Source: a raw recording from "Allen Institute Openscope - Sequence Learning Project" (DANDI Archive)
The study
Head-fixed mice on a running wheel passively watch three 2 s natural movie clips (A, B, C) while two-photon microscopy images four visual cortical areas at two depths each. Sessions in random order, with a grey screen added, come before and after training on the fixed sequence A-B-C. The study asks whether cortical neurons come to predict a learned sequence.

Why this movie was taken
It is one recording of many, not chosen for what it shows, from a random-order session after three training sessions. Awake female mouse 687158 (133 days, Cux2-CreERT2;Camk2a-tTA;Ai93), posteromedial visual cortex (PM), 175 µm deep, 46 min into the session; running speed 0 throughout. GCaMP6f in upper-layer excitatory neurons brightens when a cell fires. Left: fluorescence. Right: same field as dF/F against each pixel's clip median, black 0%, white +35%; drops are not shown, and flickering speckle is noise. 142 frames, about 0.42 s apart (4 raw frames averaged), 0-59.32 s; 1.18 µm per pixel. Smoothed; motion-corrected by the authors. Onsets (s): A -1.2, C 0.8, A 2.8, 4.8, 6.8, 8.8, C 10.8, B 12.8, A 14.8, C 16.8, grey 18.8, B 20.8, grey 22.8, C 24.8, B 26.8, C 28.8, A 30.8, B 32.8, 34.9, grey 36.9, C 38.9, A 40.9, grey 42.9, A 44.9, C 46.9, B 48.9, 50.9, 52.9, C 54.9, A 56.9, B 58.9.

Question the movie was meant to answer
Which cells, if any, change in fluorescence, when, and is there any relation to the clips or grey screen?

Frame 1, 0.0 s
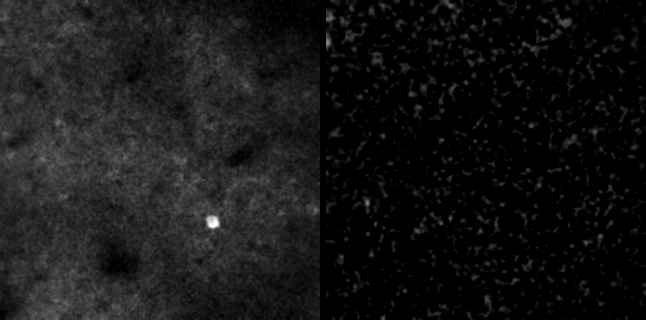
This is a sheet of upper-layer excitatory neurons in PM, a higher visual area that receives input from primary visual cortex, filmed in an awake mouse sitting still. When one of these neurons fires, calcium enters through voltage-gated channels and binds GCaMP6f, so its soma brightens within a few hundred milliseconds at most and fades over roughly a second. Single spikes may be lost here. Dendrites and axons packed between the somata give the diffuse neuropil glow, while the dark patches are probably blood vessels, which carry no indicator or shade the tissue below. The clips arrive in random order, so a visual response should recur with the same clip or with the switch to grey; a cell that fires once cannot be tied to either.

Clip A has been on for 1.2 s, and the population looks quiet: dF/F shows only speckle, coarser where baseline fluorescence is low, with no convincing soma-shaped rise. One compact, soma-sized body is far brighter than the tissue around it yet absent from dF/F, so it is near its own median. It could be a cell with unusually high indicator or resting calcium, perhaps an unhealthy one, or one firing steadily; its brightness alone is not evidence of a response to A.

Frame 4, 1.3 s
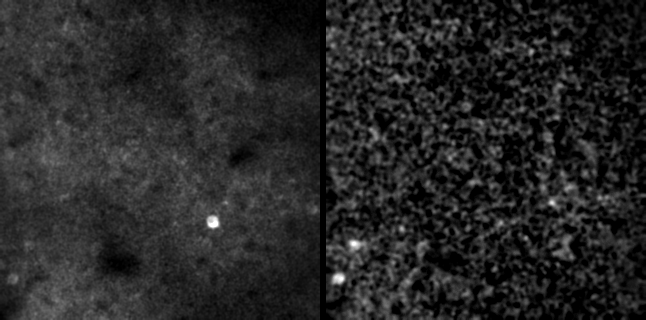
A few scattered neurons now fire while the neuropil around them brightens, so the quiet at the start was brief. Late in clip A, at about 0.4 s, a close pair of spots on the left side of the field, probably small somata or processes, rises and is gone by the next frame. At 0.8 s, right at the switch to C, a soma near the lower left edge lights up. It stays about 25% above baseline at 1.3 s, outlined as a faint ring in raw fluorescence, as expected for GCaMP excluded from the nucleus, and a second cell about 45 µm away has joined it. Two weaker spots at 0.8 s do not last.

The tissue as a whole brightens by about 6% over the first 1.3 s, less in the large dark patch, which fits summed activity in dendrites and axons. The tissue pattern stays in register throughout, so movement is a poor explanation. The rise began before C, so C cannot be its only cause. The lower-left soma's onset is too close to the switch, given the averaging, to call a response; repeats of C will test that.

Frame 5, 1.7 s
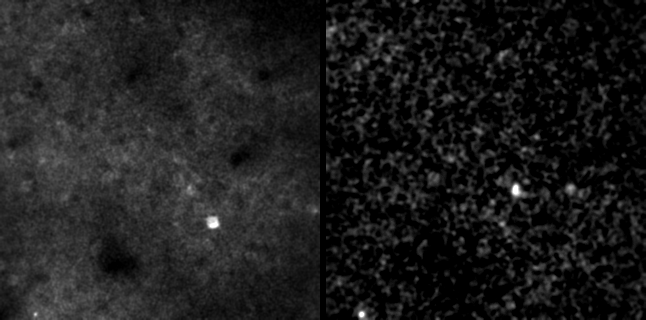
The set of active cells turns over within one frame, 0.9 s into clip C, as brief calcium transients end in some cells and begin in others. The lower-left soma and its companion are back near baseline. GCaMP6f commonly loses most of a small transient in 0.4 s, so the end of a short burst is enough to explain this. New signals appear elsewhere: a strong, compact one near the middle of the field, about 30% above baseline, a weaker, rounder one some 65 µm from it that could be a soma, and a small one at the bottom edge. The strong and bottom-edge signals also show in raw fluorescence, so they are not just noise. They are small enough to be dendrites or the caps of somata lying mostly out of plane.

The neuropil glow fades too, from about 4% to 1% above its usual level. The vessels and other fixed landmarks show no abrupt change, so these swings are better read as activity, though a very small depth change cannot be excluded. One presentation cannot link any of these cells to C.

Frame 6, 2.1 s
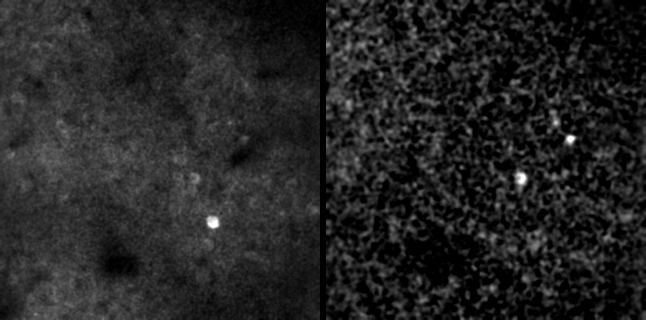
The active cells turn over a second time, 1.3 s into clip C, again as short bursts hand over from one cell to another. The strong central signal, its rounder companion and the bottom-edge spot have gone. A soma about 16 µm from the central spot now shows a clear ring in raw fluorescence and stands nearly 30% above baseline. It is probably a different neuron, or perhaps the body of a cell whose dendrite was seen before. Two smaller signals, one strong and one weak, appear farther off. None can yet be tied to C.

The neuropil brightens again, over the whole field and slightly more on the left. The tissue pattern is no different from that of the previous frame, so this second rise within a second looks like fluctuating activity rather than tissue moving through the focal plane.

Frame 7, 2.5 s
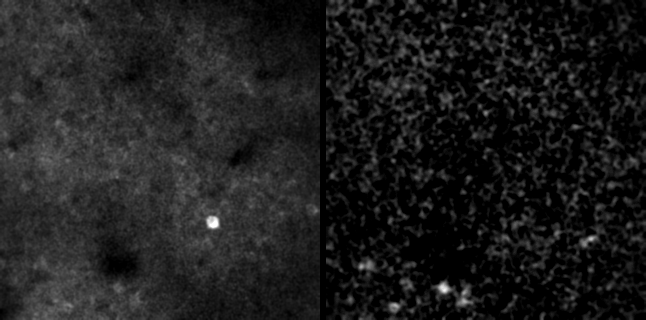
The set of bright cells turns over a third time in about 1.2 s, now 1.7 s into clip C, which points to very brief bursts in many different neurons. The ring-shaped soma, nearly 30% above baseline at 2.1 s, has dropped to the speckle level in dF/F and its ring is gone from raw fluorescence. That is quick but possible for GCaMP6f after a few spikes, since most of a small transient decays within 0.4 s.

A small group of new signals appears below and beside the large dark patch, with another, elongated one farther off toward the opposite side. The strongest has a matching faint spot in raw fluorescence. Neighbouring neurons may be firing together through shared input; the fixed landmarks do not move, so a tilt that brings one strip of tissue into focus is less likely. The neuropil has dimmed over most of the field. None of this can yet be assigned to C.

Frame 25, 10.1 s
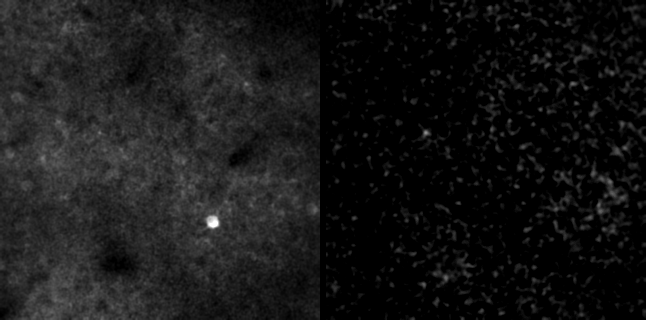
A neuron upslope of the small vessel now fires near the end of each of the first three of four back-to-back clip A's, the first repeatable, clip-timed activity. Its soma peaks at 4.6 s, 6.7 s and 8.8 s, at about 160%, 105% and 75% above baseline, and nearly returns to baseline in between. Each rise starts before the next clip does, so the spikes come late in the running A and are not a response to its restart. The fixed landmarks and the very bright body hold steady, so this is firing.

A neighbour about 45 µm away brightens weakly around the same times. A third soma, on the left side of the field, is faint at 5.0 s but strongest at 9.3 s, 0.5 s into the fourth A, so it follows its own schedule. The lower-left soma also fires at 4.6 s, late in A. Smaller spots come and go out of step.

By 10.1 s the group is silent. A response to a late segment of A is the best reading, although a spontaneous 2 s rhythm during four identical clips would look alike. In another recording from this mouse the same soma again tends to fire 1.7-1.9 s into A, though not only then, which favours the clip.

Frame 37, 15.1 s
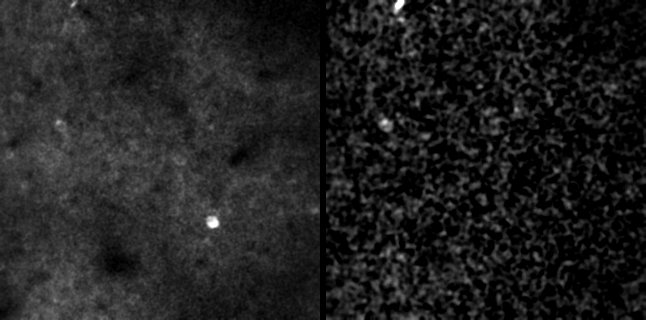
The late-A firing returns a fourth time, more weakly, before the clips change to C, B and back to A. The strong soma upslope of the vessel and the left-side soma both start to rise at 10.5 s, 1.7 s into the fourth A, and peak near 30% at 10.9 s. C is then only 0.1 s old, so their spikes belong to A. The left-side soma lights again at 15.1 s, 0.3 s into the next A. It lies exactly where the left-side cell fired at 5.0 and 9.3 s, so its activity so far clusters around the start and end of A. The strong soma stays quiet through C and B.

The other signals are brief: one at the bottom edge during C, the lower-left soma weakly at 12.2 s, 1.4 s into C, a close pair near the vessel late in C, and a central spot early in B. At 15.1 s an elongated body, perhaps a dendrite or cut-off soma, flares at the top edge while diffuse neuropil brightens. The tissue stays in register, so both are probably activity.

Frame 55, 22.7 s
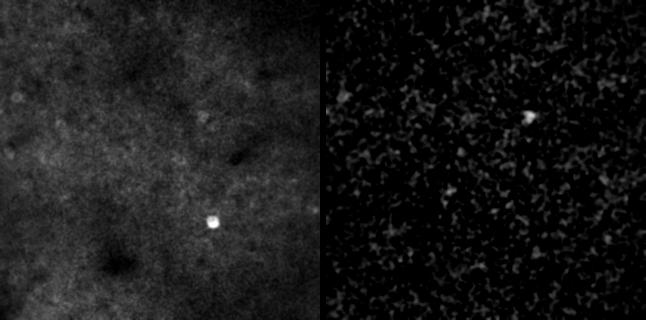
Individual neurons fire at distinct moments of C and B, and two of them have fired in an earlier C. From 17.2 s, 0.4 s into C, a soma bordering the large dark patch rises to about 24%, and at 17.7 s a signal next to the very bright body joins it. The lower-left soma is silent at the end of A, starts to rise at 17.7 s and reaches about 50% by 18.5 s, late in C. It also lit up early in the first C, so a preference for C becomes plausible, with variable timing. The weak neighbour of the strong soma is bright 0.1 s into grey, so its spikes probably belong to late C. The strong soma itself is only faintly above baseline in grey, and by 1.4 s the field is nearly silent.

During B, the top-edge body brightens at 21.5 s with the neuropil and then fades in steps, as a calcium transient does. A mid-field neuron flashes to about 50% at 22.3 s, 1.5 s into B. At 22.7 s, 1.9 s into B, a soma upslope of the vessel fires with a clear ring in raw fluorescence. It lies about 18 µm from the strong soma, so it is a different neuron and does not weaken that cell's link to A.

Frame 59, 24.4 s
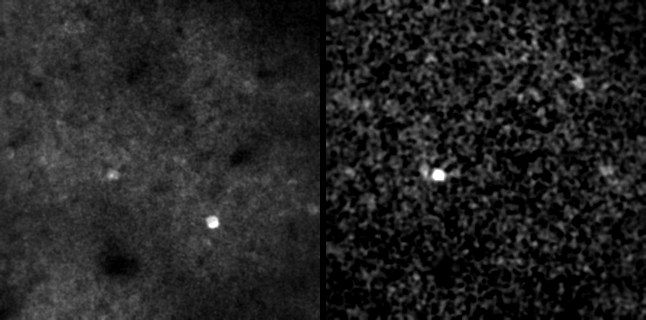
The tissue goes quiet soon after the switch from B to grey, then recovers while the screen is still grey, so grey alone does not keep this population silent. The neuron upslope of the small vessel is back at baseline at 23.1 s, 0.3 s into grey, and its ring is gone from raw fluorescence. The diffuse neuropil signal falls with it, stays low at 23.6 s, then rises across the field by about 5% at 24.0 s and holds at 24.4 s. Loss of visual drive followed by spontaneous activity would fit. In the earlier grey the neuropil fell less and did not rebound, so the pattern does not repeat, and the tissue pattern changes slightly at 24.0 s, so a very small movement may contribute to that step.

The clearest event is one neuron in the left half of the field, upslope of the large dark patch. It is barely above noise at 24.0 s and about 50% above baseline at 24.4 s, also in raw fluorescence, with a weak spot beside it. The tissue pattern is steady between these two frames. At 1.6 s into grey and 0.4 s before C, it is probably firing spontaneously rather than to a screen change.

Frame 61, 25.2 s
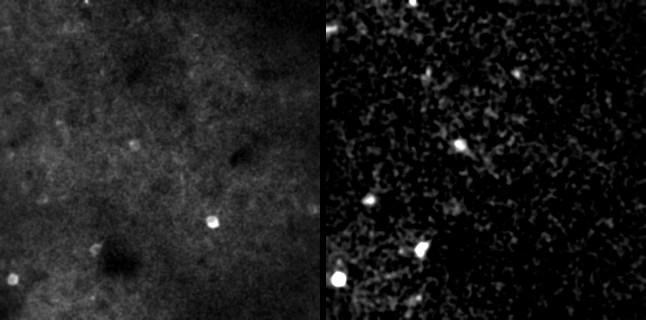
A scattered set of neurons fires together 0.4 s into clip C, with the timing of a visual onset response. At the switch, 24.8 s, they are at speckle level. By 25.2 s the lower-left soma is more than 100% and the soma bordering the large dark patch about 55% above baseline, both with clear rings in raw fluorescence. Two more rise about 30% farther upslope, along with spots at the top and left edges. These are known sites: the lower-left soma lit up in two earlier C's, and the dark-patch soma rose 0.4 s into the previous C. In two other recordings from this mouse the dark-patch soma and the brighter upslope one also fire about 0.3-0.7 s into C, so this looks like a real but unreliable response to an early segment of the clip.

The tissue pattern shows no shift across these frames, so motion is a weak rival. The neuropil dims as the cells light up, which suggests a small responsive group rather than a general rise in activity. The neuron bright at 24.4 s drops to about a fifth by 24.8 s and is silent now, an ordinary decay for a short burst, so spontaneous firing remains its best explanation.

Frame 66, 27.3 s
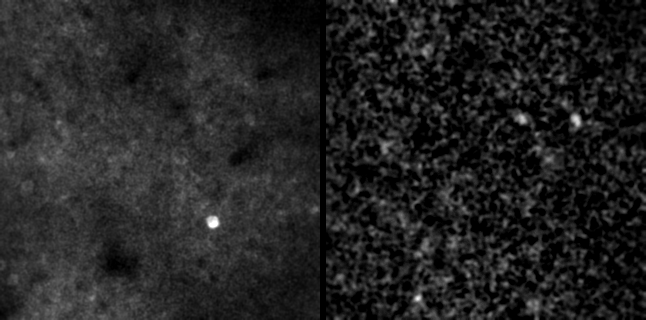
The two strongest neurons of the clip C event now fade in steps, as calcium transients do when spiking stops, which fits firing and leaves little for motion to explain. The soma bordering the dark patch falls from about 55% to 33% at 25.7 s and is almost gone at 26.1 s. The lower-left soma stays above 40% until 26.5 s, suggesting a larger burst or further spikes during C, then is near baseline by 26.9 s, an ordinary drop for GCaMP6f once spikes end. Most of the weaker members are gone or fading at 25.7 s. Both main somata had also fired during the previous C, the dark-patch soma at the same 0.4 s delay and the lower-left one later in the clip.

The neuropil is dimmest at 26.1 s and starts recovering before B arrives at 26.8 s, so B alone cannot explain its high level at 27.3 s. At 27.3 s, 0.5 s into B, two compact signals appear upslope of the small vessel, and a bottom-edge spot returns where one was weakly active at 25.2 s, so that spot is not specific to C.

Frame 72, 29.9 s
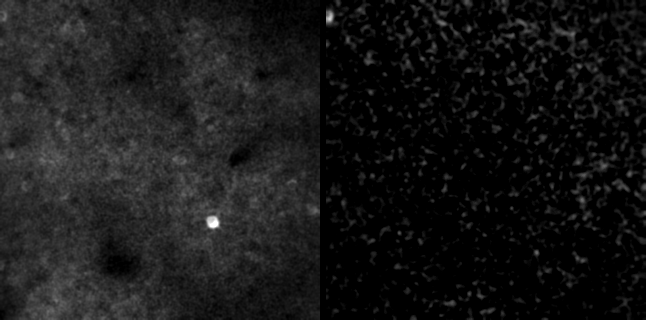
The next clip C evokes little in the cells that answered the last one, so their response is unreliable from one presentation to the next. At 29.0 and 29.4 s the lower-left soma and the mid-field soma of the earlier event are only about 10% above baseline, and the soma bordering the dark patch stays near noise. In awake visual cortex, responses to repeated natural movies vary strongly between repeats (PMC8397750), so a failure does not rule a response out.

Before C, one of the two neurons upslope of the vessel fades over 27.8 and 28.2 s like a real transient. Scattered spots and neuropil then brighten together at 28.6 s, 1.8 s into B, so C did not trigger them. At 29.4 s another mid-field soma brightens by about 24% around a ring already visible during B and is back at baseline 0.4 s later, as a short burst would be.

The bottom-edge spot returns at 29.4 s, its third appearance 0.4-0.6 s into consecutive clips C, B and C, so it may respond to clip changes. By 29.9 s almost everything is quiet, with neuropil dimmest in the lower half.

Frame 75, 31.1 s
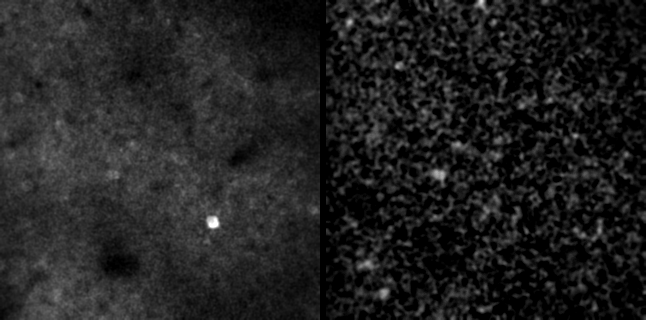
Sparse firing returns late in clip C, and the set of active neurons changes again around the switch to A at 30.8 s. At 30.3 s, 1.5 s into C, several compact signals appear at once. A spot near the bottom edge stays strong at 30.7 s, and the same place was weakly active 1.7 s into the first C. The lower-left soma rises again, to about 17% and for one frame only, which adds a weak late-C event to its earlier ones. A soma farther up the left side joins at 30.7 s and is near noise by 31.1 s. All these rises precede A.

At 31.1 s, 0.3 s into A, a soma in the left half brightens by about 19%, with matching raw fluorescence. It is the neuron that fired during grey at 24.4 s, so it is not specific to A and may simply be firing spontaneously. Diffuse neuropil brightens with it, together with a body at the top edge. The tissue pattern does not change between these frames, so shared activity explains this better than a depth shift, and the bottom spot's loss is probably ordinary decay.

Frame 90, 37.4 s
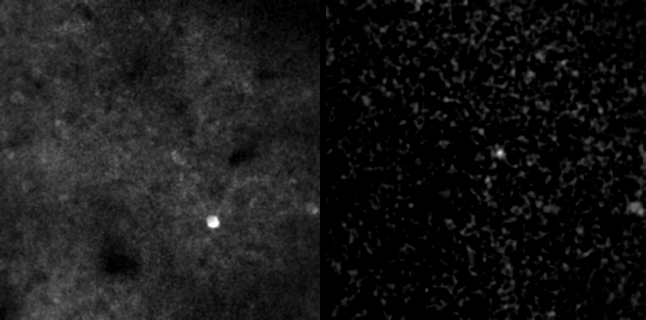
Two neighbouring neurons at the left edge fire the strongest paired transient in these recent frames, 0.4 s into the second of two consecutive B clips. Both are at speckle level at 34.9 s, yet by 35.3 s they stand about 45% and 30% above baseline and form clear rings in raw fluorescence. Both are nearly back at baseline by 35.8 s, as after a short burst. The tissue is steady, so this is firing. Neither was active 0.4 s into the first B, so any response to B is unreliable, or they fired spontaneously.

A mid-field neuron brightens modestly at 36.2 s, 1.3 s into the second B. It is the cell that flashed 1.5 s into B at 22.3 s, so a late-B response is a candidate. By contrast, the left-half neuron of 24.4 and 31.1 s fires again at 34.9 s, and has now been active in grey, in A and at a B switch, so it follows no one stimulus. The bottom-edge spot flares at 34.9-35.3 s but not after the switches to A or the first B, which weakens the idea that it follows every clip change.

At 37.4 s, 0.5 s into grey, neuropil is low, as in the previous grey, while a mid-field soma and a right-edge body brighten modestly, so grey does not silence every cell.

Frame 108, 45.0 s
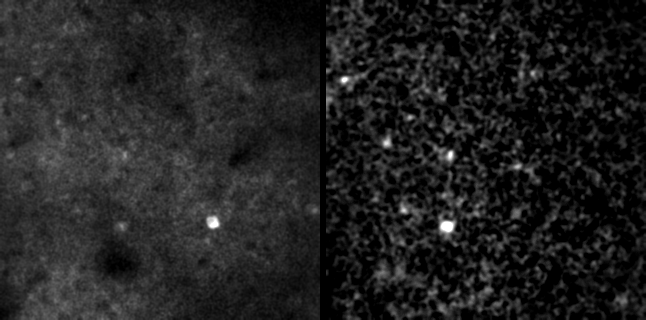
Population activity swings with only loose regard to the screen. Late in grey, at 38.7 s, a left-side neuron fires to about 50%, its faint soma also visible in raw fluorescence, so grey again fails to silence every cell. By 40.0 s, 1.1 s into C, the field is nearly silent; the dark-patch soma showed at most a faint rise 0.6 s into this C.

During A, one compact structure toward the upper left is active at both 41.2 and 42.5 s, suggesting repeated or prolonged firing. At 42.9 s, just as A gives way to grey, the soma bordering the large dark patch fires to about 45%. This is the cell that had fired 0.4 s into two C's, so it prefers C at best and is not exclusive to it. Neuropil is high at that moment, then drops by about 5% within 0.4 s of grey and stays low until 44.2 s. Lost visual drive could explain this, but the C dip shows grey is not required.

Neuropil recovers before grey ends. At 45.0 s it and several cells are bright, led by a different soma just upslope of the dark patch, about 40 µm from the first. With A only 0.1 s old, its spikes probably began in grey.

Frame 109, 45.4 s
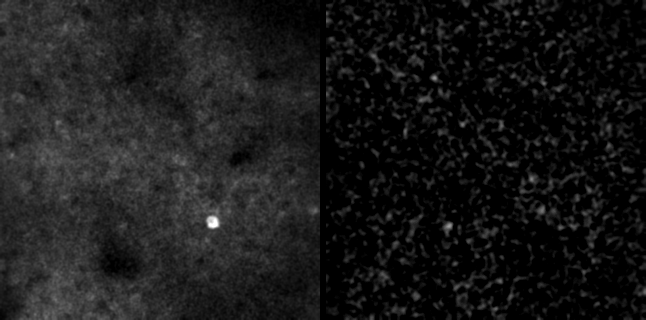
The active cells and much of the surrounding neuropil fall quiet together, 0.5 s into clip A, so this A evokes no clear onset response at this moment. The soma just upslope of the large dark patch drops from about 50% to 15% above baseline at the same place, and it nearly disappears from raw fluorescence. That remnant fits a calcium transient ending as its spikes stop, at the usual speed for GCaMP6f. The weaker cells upslope reach speckle level, as smaller signals would by ordinary decay.

The neuropil dims over the whole field, by nearly 4% in the left half and about 2% in the right. The vessels and the very bright body keep their positions and outlines, so a fall in local activity explains this better than tissue motion, and the uneven size may only reflect where activity had been strongest. Suppression by A is possible, but one presentation cannot show it, and the preceding rise had itself begun in grey.

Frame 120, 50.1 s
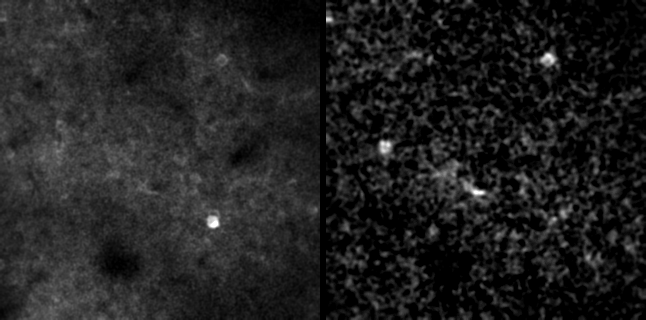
The lower-left soma fires again at a clip C, which strengthens its preference for C. It stands about 60% above baseline at 47.1 and 47.5 s with a clear soma ring, decays by 48.0 s and rises slightly again at 48.4 s. This is the soma that was active in the C's starting at 0.8, 16.8 and 24.8 s, and weakly late in two others. At 47.1 s C is only 0.2 s old, so the first spikes may have come at the very end of A, but most of the activity lies within C. Another cell, toward the upper right, rises with it.

Before this, at 45.9 s, 1.0 s into A, two neighbouring neurons between mid-field and the very bright body fire together, at about 50% and 25%, and are near noise again 0.4 s later.

The neuropil sinks about 4% at 48.0 s, 1.1 s into C, and recovers by 48.4 s. Such dips came at a similar point in three of the last four C's, but the first three C's show none and dips also occur in A and grey, so this is not a reliable clip effect.

By 50.1 s, 1.2 s into B, two ring-shaped somata and a dendrite-like process brighten together.

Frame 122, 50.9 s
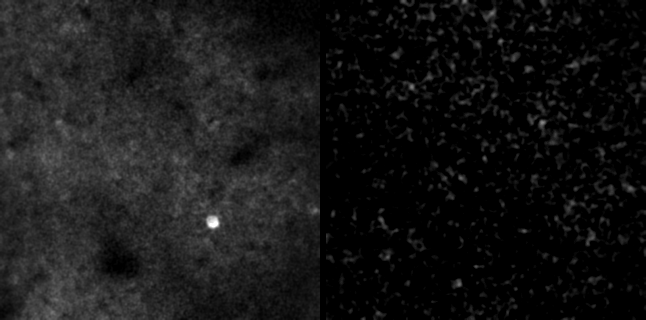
The population turns over and then falls almost silent within 0.8 s, all before the second B can have had any effect. By 50.5 s, 1.6 s into the first B, both ring-shaped somata and the dendrite-like process have dropped to speckle level. A neighbouring pair at the lower left is now bright, at about 20-30% above baseline and at least one with a faint ring in raw fluorescence, and weaker signals flank the very bright body and the right edge. By 50.9 s these are gone too, and neuropil is about 2% below its usual level, most of all in the lower left.

Losing two sets of modest signals in successive 0.4 s steps is within the normal decay of GCaMP6f, so brief bursts followed by a real lull can explain this. The tissue pattern is steady at 50.5 s but changes slightly at 50.9 s, so a very small movement may add to the second loss.

This dip falls as one B ends and the next begins, which further weakens the idea that neuropil dips belong to clip C.

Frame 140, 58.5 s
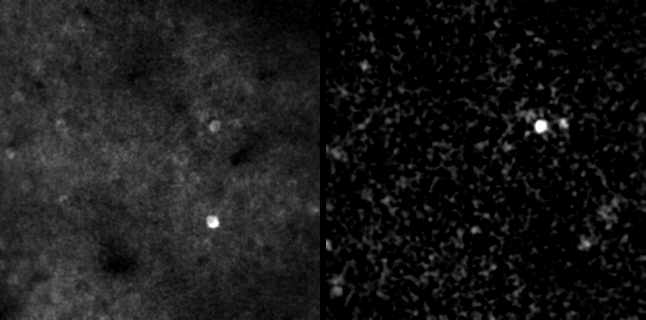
Several neurons now repeat their earlier clip timing while others ignore it. The mid-field neuron that fired late in B fires again 1.3 and 1.4 s into the two B's here (52.2 and 54.3 s). The lower-left soma fires strongly in C, reaching 100% at 56.4 s, and is only fading when A begins, which supports its C preference. The left-side soma rises at 57.2 s, 0.3 s into A. By 58.5 s, 1.6 s into A, the strong soma upslope of the small vessel saturates dF/F with a clear ring, again late in A; the upslope cell that fired late in B is a separate neuron. The strong soma and its weak neighbour also fire 1.5 s into C at 56.4 s, so late A is a preference and not a rule.

Nearby, a narrow, process-like signal appears 0.5 s into B (53.4 s), a compact body about 20 µm from it joins by 54.3 s, and the body stays detectable through C and A. They could be one neuron and its dendrite firing repeatedly, tied to no one clip.

Neuropil is again low 1.1 s into C, but it was already low late in B. The top-edge body returns with diffuse brightening at 53.4 s without any shift of the tissue, so shared activity is likely.

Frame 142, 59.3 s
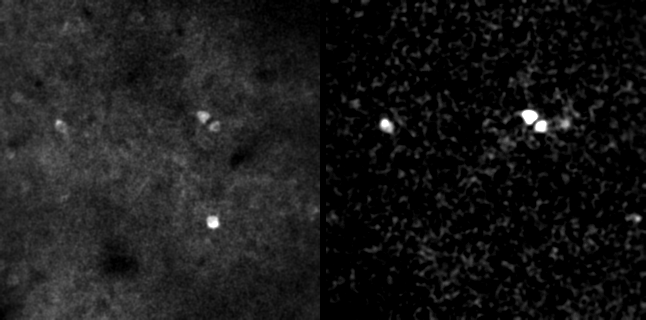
The last interval ends with two more neurons joining the strong soma upslope of the small vessel, 0.4 s into clip B. That soma rose late in A, peaks at about 90% at the switch (58.9 s) and still forms a clear ring at 59.3 s, so B did not start its firing; this repeats its late-A timing. Its adjacent neighbour, about 18 µm away, is faint at 58.9 s and reaches about 95% by 59.3 s. This is the soma that fired 1.9 s into B at 22.7 s, so it has now been active early and late in B. The left-side soma, only faintly up at 58.9 s, brightens to about 37% at the same time; its earlier firing was mostly near the start or end of A. The tissue holds steady and the neuropil does not join in, so firing of individual cells explains this better than motion.

The timing suits an onset response to B, but other B's lacked one in these cells, and they could equally be following the neighbour's late-A activity or co-firing spontaneously. The recording ends before any decay or repeat, so a B onset response remains a candidate, while the strong soma's link to late A is better supported.

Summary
Upper-layer excitatory neurons in PM fire sparsely here, while dendrites and axons around them carry a shared neuropil signal. Spikes admit calcium, GCaMP6f brightens, and most somata lose about three quarters of a transient within 0.4 s, so different small sets of cells take turns quickly. The mouse sits still, and the tissue stays in register to well under a micrometre with only slow, slight drift, so these turnovers are mostly firing. A soma upslope of the small vessel peaks at 4.6, 6.7 and 8.8 s, weakly at 10.9 s, and again at 58.9 s. The lower-left soma is most active at 18.5, 25.2-26.5, 47.1-47.5 and 56.4-57.2 s. A soma bordering the large dark patch fires at 17.2, 25.2 and 42.9 s, and a mid-field neuron at 22.3, 36.2, 52.2 and 54.3 s. A left-edge pair fires at 35.3 s, and three neurons are bright at 59.3 s. Between these the field is almost silent, for example at 40.0, 48.0 and 50.9 s.

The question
Yes: individual neurons clearly change fluorescence, and a few do so with a repeatable, though unreliable, relation to the clips. The lower-left soma is active in six of eight C's, in no B or grey, and outside C mainly once, late in A. The dark-patch soma rises 0.4-0.6 s into four of eight C's, two of them barely above noise, and once as A gave way to grey. The mid-field neuron fires 1.3-1.5 s into four of eight B's and never at that point of A, C or grey. The strong upslope soma fires late in five of ten A's and once late in C. One minute of clips in random order is thin evidence alone, but two other recordings from this mouse support it. Of 78 active sites, nine keep the same preferred clip and 0.4 s segment in all three, against about three expected by chance. The scattered group at 25.2 s is therefore probably a response to early C. Other cells follow no clip, and one fired in grey, in A and at a B switch. Neuropil fell after all four grey onsets, but by very different amounts, and cells fired in grey at 24.4 and 38.7 s. Prediction of a learned sequence cannot be judged here.

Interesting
The tuned cells fire at particular moments within a clip, not simply at its start. They may respond to features that appear then, as sparse, time-locked movie responses do in primary visual cortex (PMC8397750). I am fairly sure of the timing, unsure of the feature. Averaging every repeat in the session and comparing with the frames shown would test it.

Neighbouring neurons sometimes fire together, at 35.3, 45.9 and 59.3 s. They could share input or be connected, or light from one soma could leak into the other's signal. I am fairly sure of the joint brightening, unsure of the cause. Segmenting cells, subtracting neuropil and comparing pair correlations with distance would test it.

Neuropil swings by about 4% either way although running speed is zero, for example bright at 45.0 s and low at 48.0 s, without matching movement. Arousal could drive this; pupil and face video would test it.

One compact body stays far brighter than the tissue without a matching transient, and sits in the same place in recordings one and two days earlier. It may be a neuron with excess indicator, perhaps unhealthy, or an autofluorescent deposit. Its persistence is sure, its identity not; an emission spectrum and a z-stack would help.

